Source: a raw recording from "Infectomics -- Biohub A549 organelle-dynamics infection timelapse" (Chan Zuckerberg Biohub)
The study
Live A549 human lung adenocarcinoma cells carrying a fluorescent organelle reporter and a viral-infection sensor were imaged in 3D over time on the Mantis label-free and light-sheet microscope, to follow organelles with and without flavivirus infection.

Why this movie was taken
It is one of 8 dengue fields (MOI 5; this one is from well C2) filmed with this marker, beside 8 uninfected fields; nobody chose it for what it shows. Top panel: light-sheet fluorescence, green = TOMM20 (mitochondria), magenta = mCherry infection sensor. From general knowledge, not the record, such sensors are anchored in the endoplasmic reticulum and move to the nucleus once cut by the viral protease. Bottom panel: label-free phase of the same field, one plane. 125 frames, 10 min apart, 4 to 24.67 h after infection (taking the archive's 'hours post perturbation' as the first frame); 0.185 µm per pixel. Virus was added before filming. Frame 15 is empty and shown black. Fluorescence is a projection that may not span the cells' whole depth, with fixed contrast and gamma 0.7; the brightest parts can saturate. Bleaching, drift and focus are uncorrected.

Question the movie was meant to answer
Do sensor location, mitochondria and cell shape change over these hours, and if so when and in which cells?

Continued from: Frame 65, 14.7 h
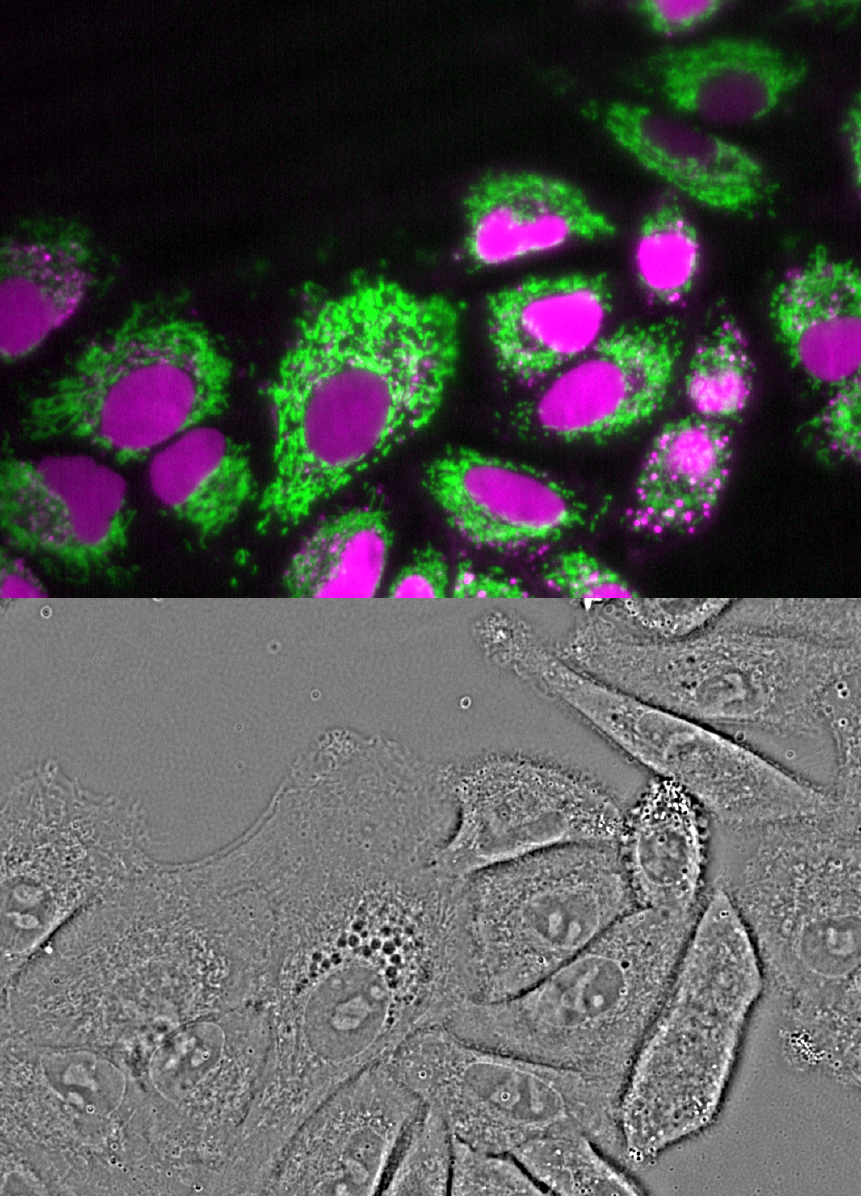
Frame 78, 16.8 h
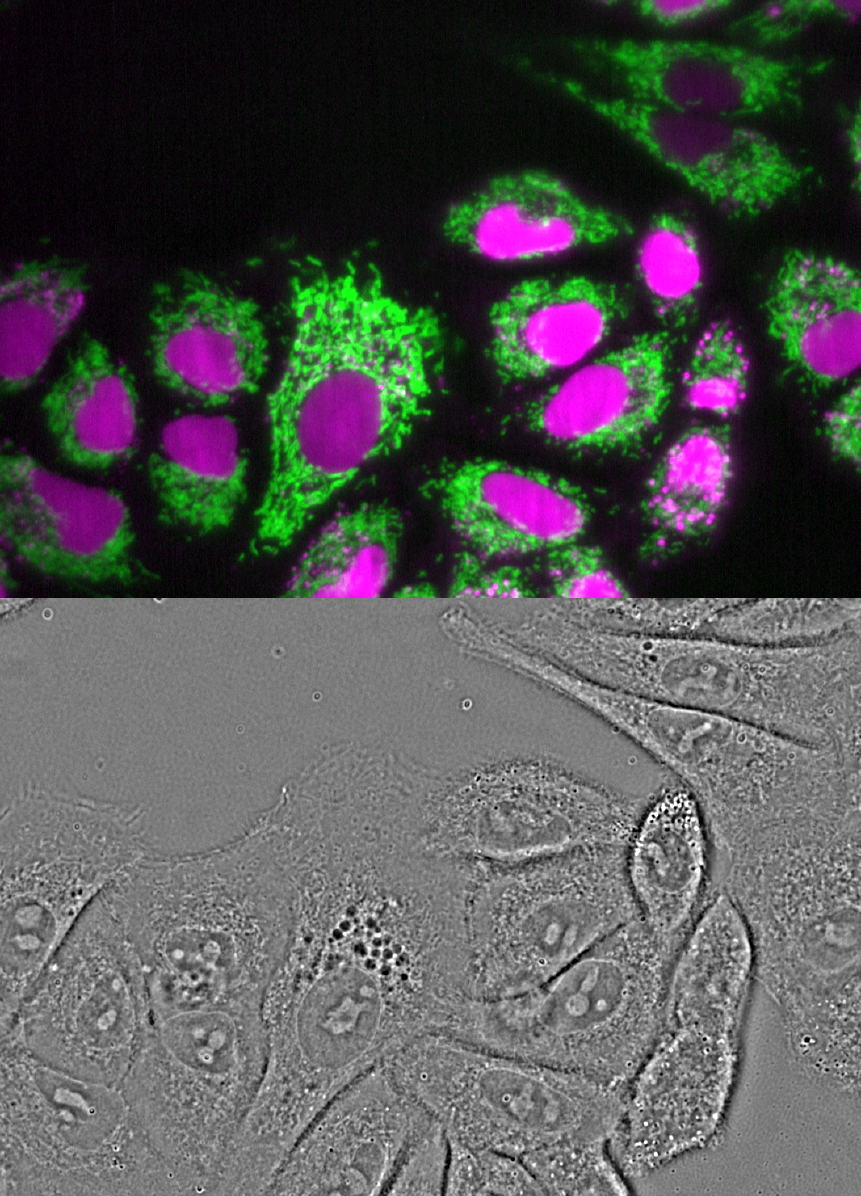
The upper cell of the left group divides, and its freed mCherry disperses and returns to the daughters' nuclei. By 15.0 h the cell has rounded, with mCherry spread among short mitochondria. Two blebbing cells are present at 15.3 h, and by 15.7 h mCherry is regathering in re-formed nuclei. By 16.8 h both daughters are flat, with nuclear mCherry close to the mother's level, so re-import again fits better than a burst of cleavage. Neighbouring nuclei keep their mCherry throughout, as expected of separate cells.

The upper compact daughter smooths by 15.0 h, blebs again near 16.2 h and smooths once more. This reversible cortical blebbing argues against terminal death, though stress remains possible. Compact cells in an uninfected field also stay round and knobbly after dividing at this time, so the surface change alone is no sign of infection. mCherry sharpens into a nucleus in its sister and brightens centrally in the lower compact cell.

The upper-right daughters' nuclei stay dim, so sensor activation remains uneven. The bright-TOMM20 cell keeps its vacuoles and short, curled mitochondria, some again reaching toward the lamella. Networks are shorter than at the start in several sensor-bright cells, but also in uninfected ones.

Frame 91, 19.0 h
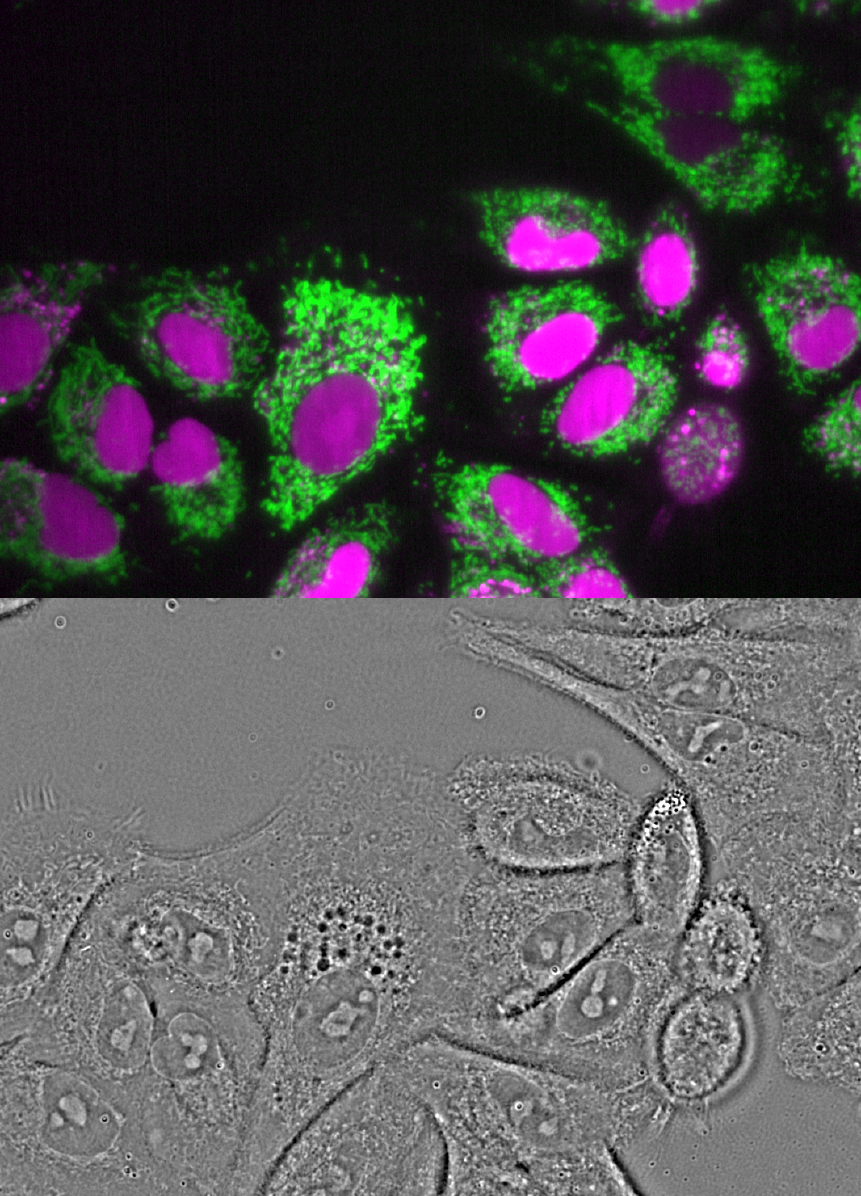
The lower compact cell abruptly enters what is most likely mitosis. It is still elongated with a central mCherry-filled nucleus at 18.7 h, but by 19.0 h it is a smooth sphere on retraction fibres and mCherry has spread through its body. Nuclear envelope breakdown would release the freed sensor this way, although death with a leaking nucleus remains possible; division and mCherry regathering would settle it.

The upper compact daughter's sister, touching this cell, rounds and blebs from about 18.7 h but keeps a compact mCherry-filled nucleus. That fits cortical contraction or stress better than mitosis, resembling its sister's reversible episodes.

The upper first-pair cell draws in its margin and thickens around its lobed nucleus. The bright-TOMM20 cell pulls in its rear mitochondrial extension, leaving short, curled mitochondria crowded toward the front, while its vacuoles persist. The upper-right daughters' nuclei remain dim. Mitochondria in the first and second pairs are now in shorter pieces than early in the movie; networks in uninfected fields have also shortened, so ageing of the culture or imaging stress could contribute.

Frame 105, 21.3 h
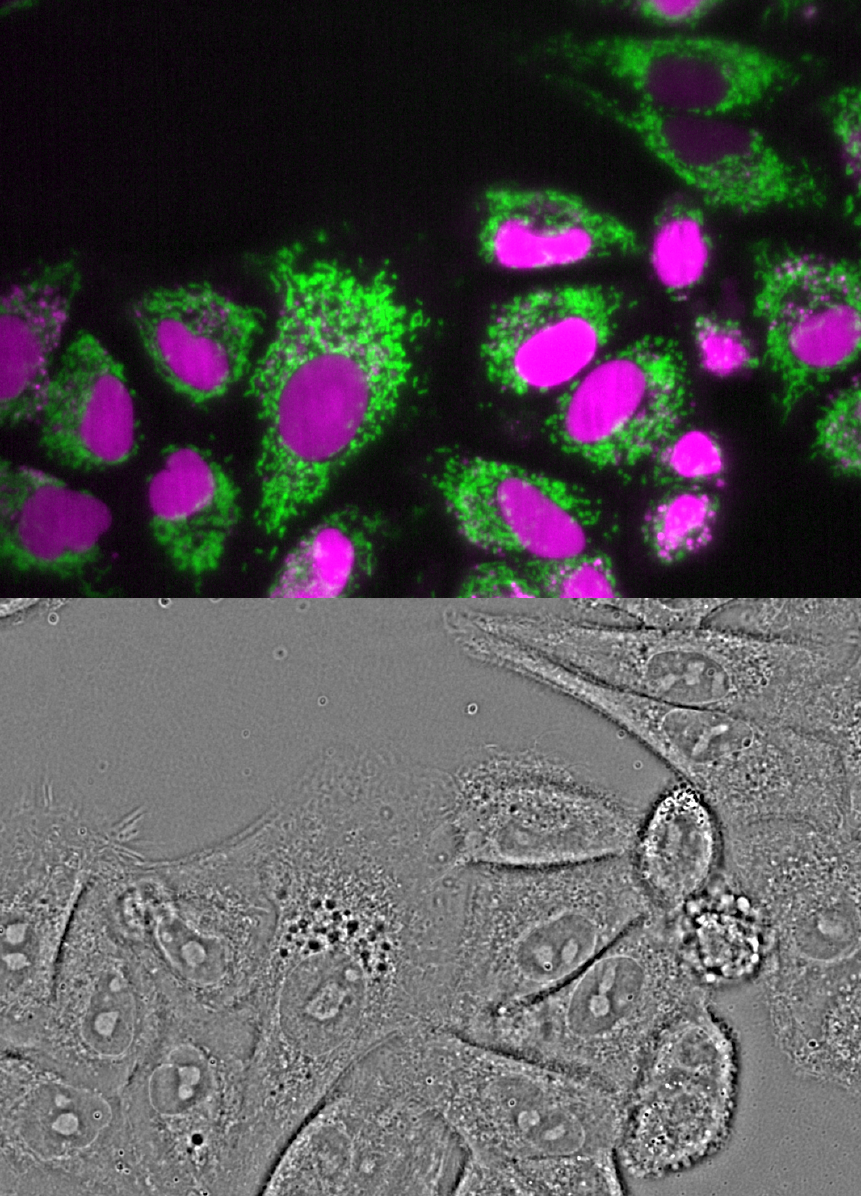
The lower compact cell completes division, confirming mitosis over death. It is still a sphere with dispersed mCherry at 19.3 h, but by 19.8 h it is two cells with mCherry already back in their nuclei. Such fast return again fits re-import of freed sensor. The lower daughter keeps more of the puncta, as expected if lysosomes or aggregates are partitioned by chance, and both re-spread side by side by 21.3 h.

The blebbing compact cell above them smooths into a sphere by 20.5 to 21.0 h without dividing, then erupts into large blebs at 21.3 h, while its mCherry-filled nucleus turns dimmer and irregular. This is more violent than its earlier episode, so early apoptosis is now a serious possibility, though it could still recover. Its elongated sister also shortens and rounds.

In the left group, two touching nuclei separate as the cells spread apart. The bright-TOMM20 cell's mitochondria loosen from their frontal crowding but are now mostly short pieces, where the same cell had long threads at 10.8 h. The upper-right nuclei remain dim. Other networks have shortened less, and uninfected cells show a similar drift, so fragmentation does not yet mark infection.

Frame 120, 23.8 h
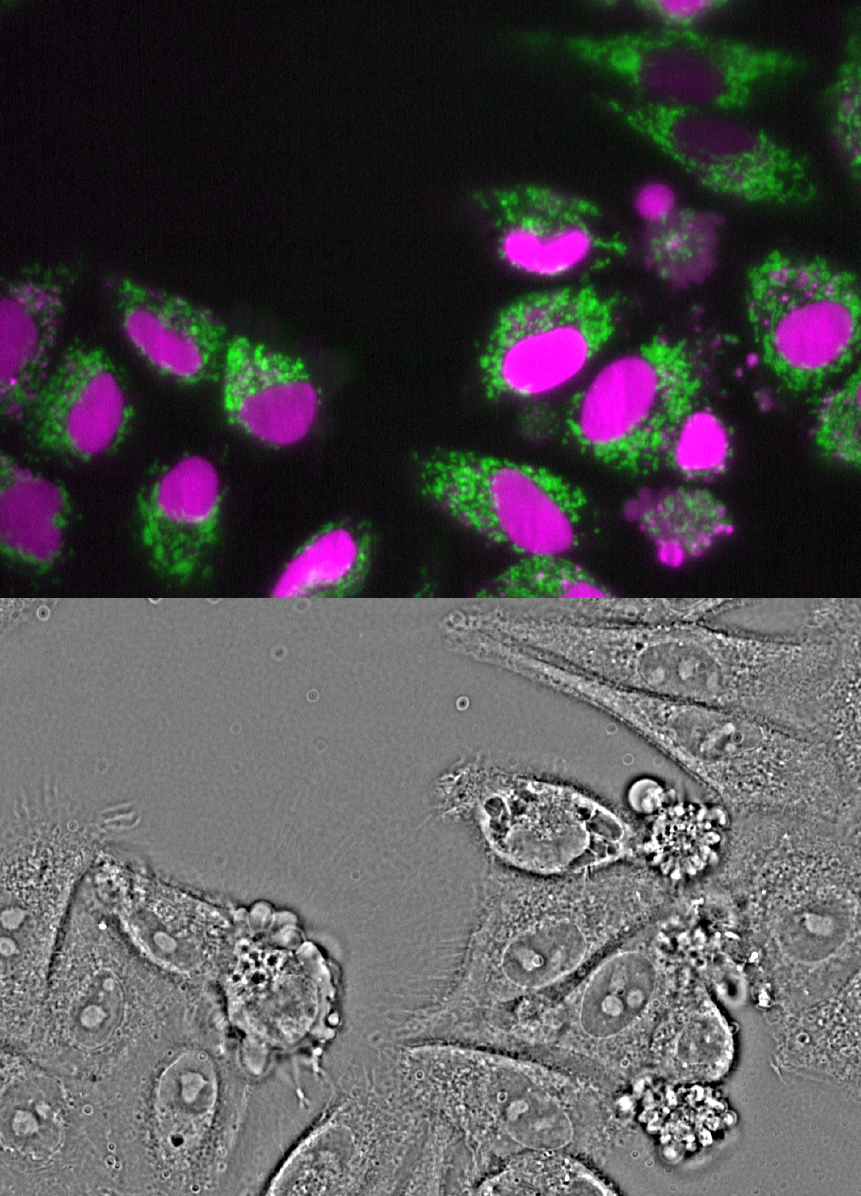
Cell death now takes over the compact group, probably by apoptosis. The violently blebbing cell loses its compact nucleus by 21.5 h, within ten minutes of the 21.3 h eruption; mCherry first spreads faintly through its body, then fades as the cell breaks into fragments, so the death suspected at 21.3 h was real. The lower daughter of the 19.8 h division blebs at 23.3 h while its nucleus is still bright. By 23.7 to 23.8 h it and the upper compact daughter are clusters of blebs with mCherry spread through body and blebs, suggesting leaky nuclei inside membranes that still hold protein.

The bright-TOMM20 cell, still spread at 23.7 h, collapses by 23.8 h, withdrawing its lamella and crowding its mitochondria beside a nucleus that keeps its mCherry. This looks like actomyosin contraction in early death, though not yet beyond doubt.

The upper first-pair cell fills with large vacuoles from about 22.2 h and its mitochondrial network thins, perhaps from stress. Other sensor-bright cells stay spread, and the dim-nucleus upper-right pair looks healthy, so sensor level alone does not set death's timing. No such death is seen in the uninfected fields at these hours.

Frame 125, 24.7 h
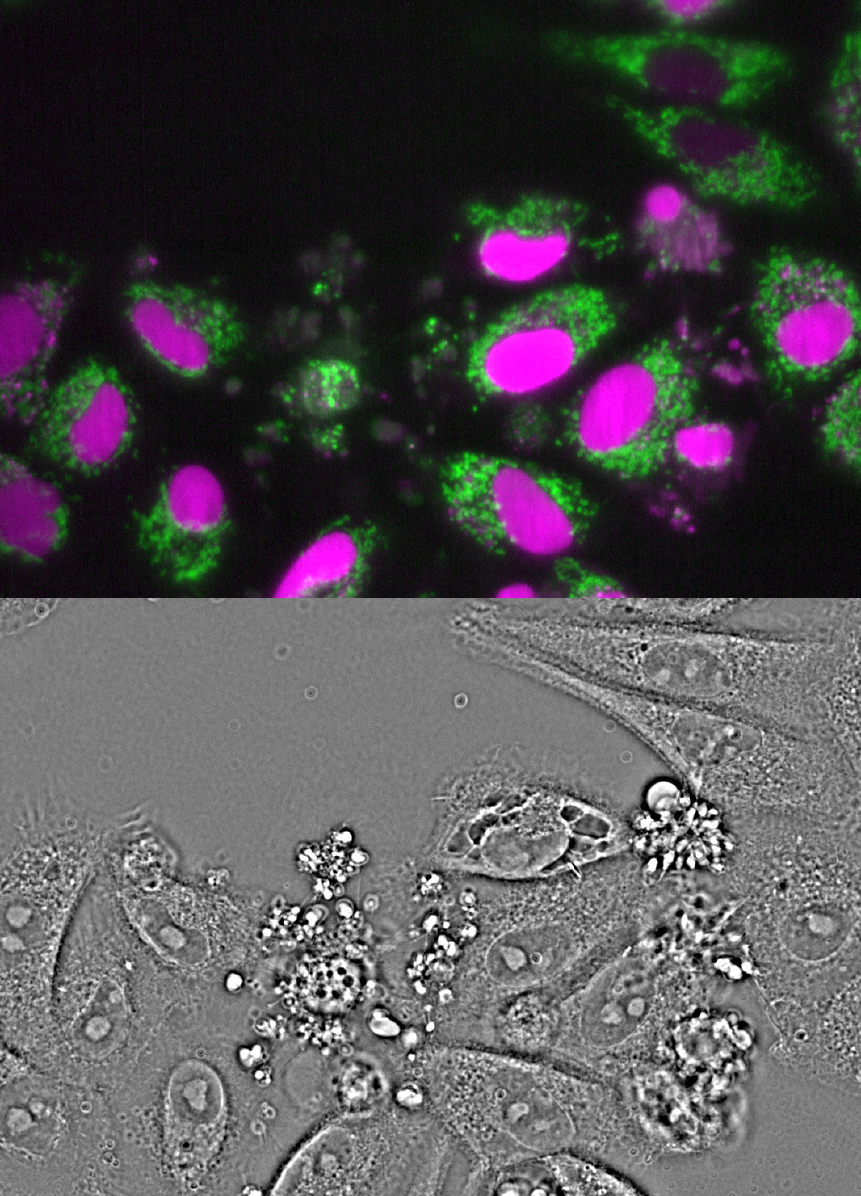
The bright-TOMM20 cell dies, settling the doubt left at 23.8 h. Its contracting cortex blebs by 24.0 h, and by 24.3 h the cell has broken into scattered vesicles, as in apoptosis. Its mitochondria part from a rounded, nucleus-bearing body that holds mCherry until 24.5 h but is a pale ghost at 24.7 h, so that membrane probably ruptured (secondary necrosis). TOMM20, anchored in membrane, stays in the fragments.

The lower compact daughter loses its diffuse mCherry by 24.5 h but keeps puncta, also suggesting rupture. Its sister blebs from 24.5 h, and by 24.7 h its nucleus has shrunk, with mCherry spreading around it. The upper compact daughter still retains mCherry.

The vacuolated upper first-pair cell remains attached with its nucleus filled. By the end, sensor activation is widespread but uneven, while most sensor-bright spread cells survive. Their mitochondria are mostly shorter than at the start, but networks in uninfected fields shorten too. Death clusters in the compact lineage plus one high-TOMM20 cell. Similar blebbing deaths occur in other dengue fields and none is seen in three uninfected fields, so infection probably contributes, while pre-existing stress may decide which cells die first.

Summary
If the sensor is of the usual kind, dengue protease frees mCherry from the ER and nuclear import concentrates it. Nuclei were dim at 4 h. The first divided pair and the left group's upper cell brightened by 6.5 h, and the lower-edge cell by 7.3 h. The second pair rose mainly after 9.5 h. The left group's lower cell rose late and its daughters stayed moderate, while the upper cell levelled off near 10-11 h. The high-TOMM20 cell stayed dark until about 9 h, doubled by 10.8 h and kept rising. The upper-right pair stayed dim to the end. Nuclei in three uninfected fields stayed dark throughout, even after division, so the shift depends on infection. A similar sensor began to move at about 8 h [PMC9640912], so the earliest cells here are only slightly ahead.

Division continued between 5.7 and 19.8 h, even with freed sensor present: mCherry dispersed when the nuclear envelope opened and returned to daughter nuclei within tens of minutes, fitting re-import. Late in the movie the compact cells blebbed and died, the first losing its nucleus by 21.5 h. The high-TOMM20 cell collapsed at 23.8 h and fragmented by 24.3 h. Most sensor-bright spread cells survived.

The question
Largely answered for the sensor, partly for the rest. Sensor location changes clearly: the 4.0, 9.3, 13.3 and 19.0 h frames show nuclear mCherry rising cell by cell, with the upper-right pair lagging. Cell shape changes through mitosis and migration, which uninfected cells also show, and through death and vacuolation by 24.7 h; comparable deaths appear in other dengue fields and were not seen in the uninfected ones. Mitochondria do shorten: comparing 10.8 with 21.3 h, the high-TOMM20 cell goes from long threads to short pieces, and the first and second pairs also fragment. The dim-nucleus pair shortens somewhat, the sensor-bright left group little, and uninfected fields by about as much as this field overall. Dengue protease can cleave mitofusins in A549 cells [PMC4696832], but these frames give no infection-specific mitochondrial change; bleaching, focus or cell thickness could contribute.

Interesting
1. Daughters inherit freed sensor. Sisters often match, so counting bright nuclei could overstate independent infections. I am fairly confident of inheritance, since uninfected daughters stay dark, and less sure that virus is shared. Test by lineage tracking, with NS3 or double-stranded RNA staining of sisters.

2. The compact lineage blebbed reversibly from about 12 h, hours before its deaths, and was granular and rich in puncta from the start. Uninfected compact cells can also stay round and knobbly for hours after division without dying, so the shape alone is not lethal; infection may tip such cells over. The association is clear in one lineage, but the cause is unknown. Test with caspase and membrane-integrity reporters in infected and uninfected compact cells.

3. The high-TOMM20 cell gained phase-dark vacuoles by 6.5 h, before its nucleus brightened from about 9 h, and died late. An uninfected cell with a ruffling margin carried similar vacuoles, which favours macropinosomes over a viral effect; swollen endosomes remain possible. A link to death is a guess from one cell. Test with dextran uptake, LAMP1 or Rab5 labelling, and survival across TOMM20 expression levels with and without virus.

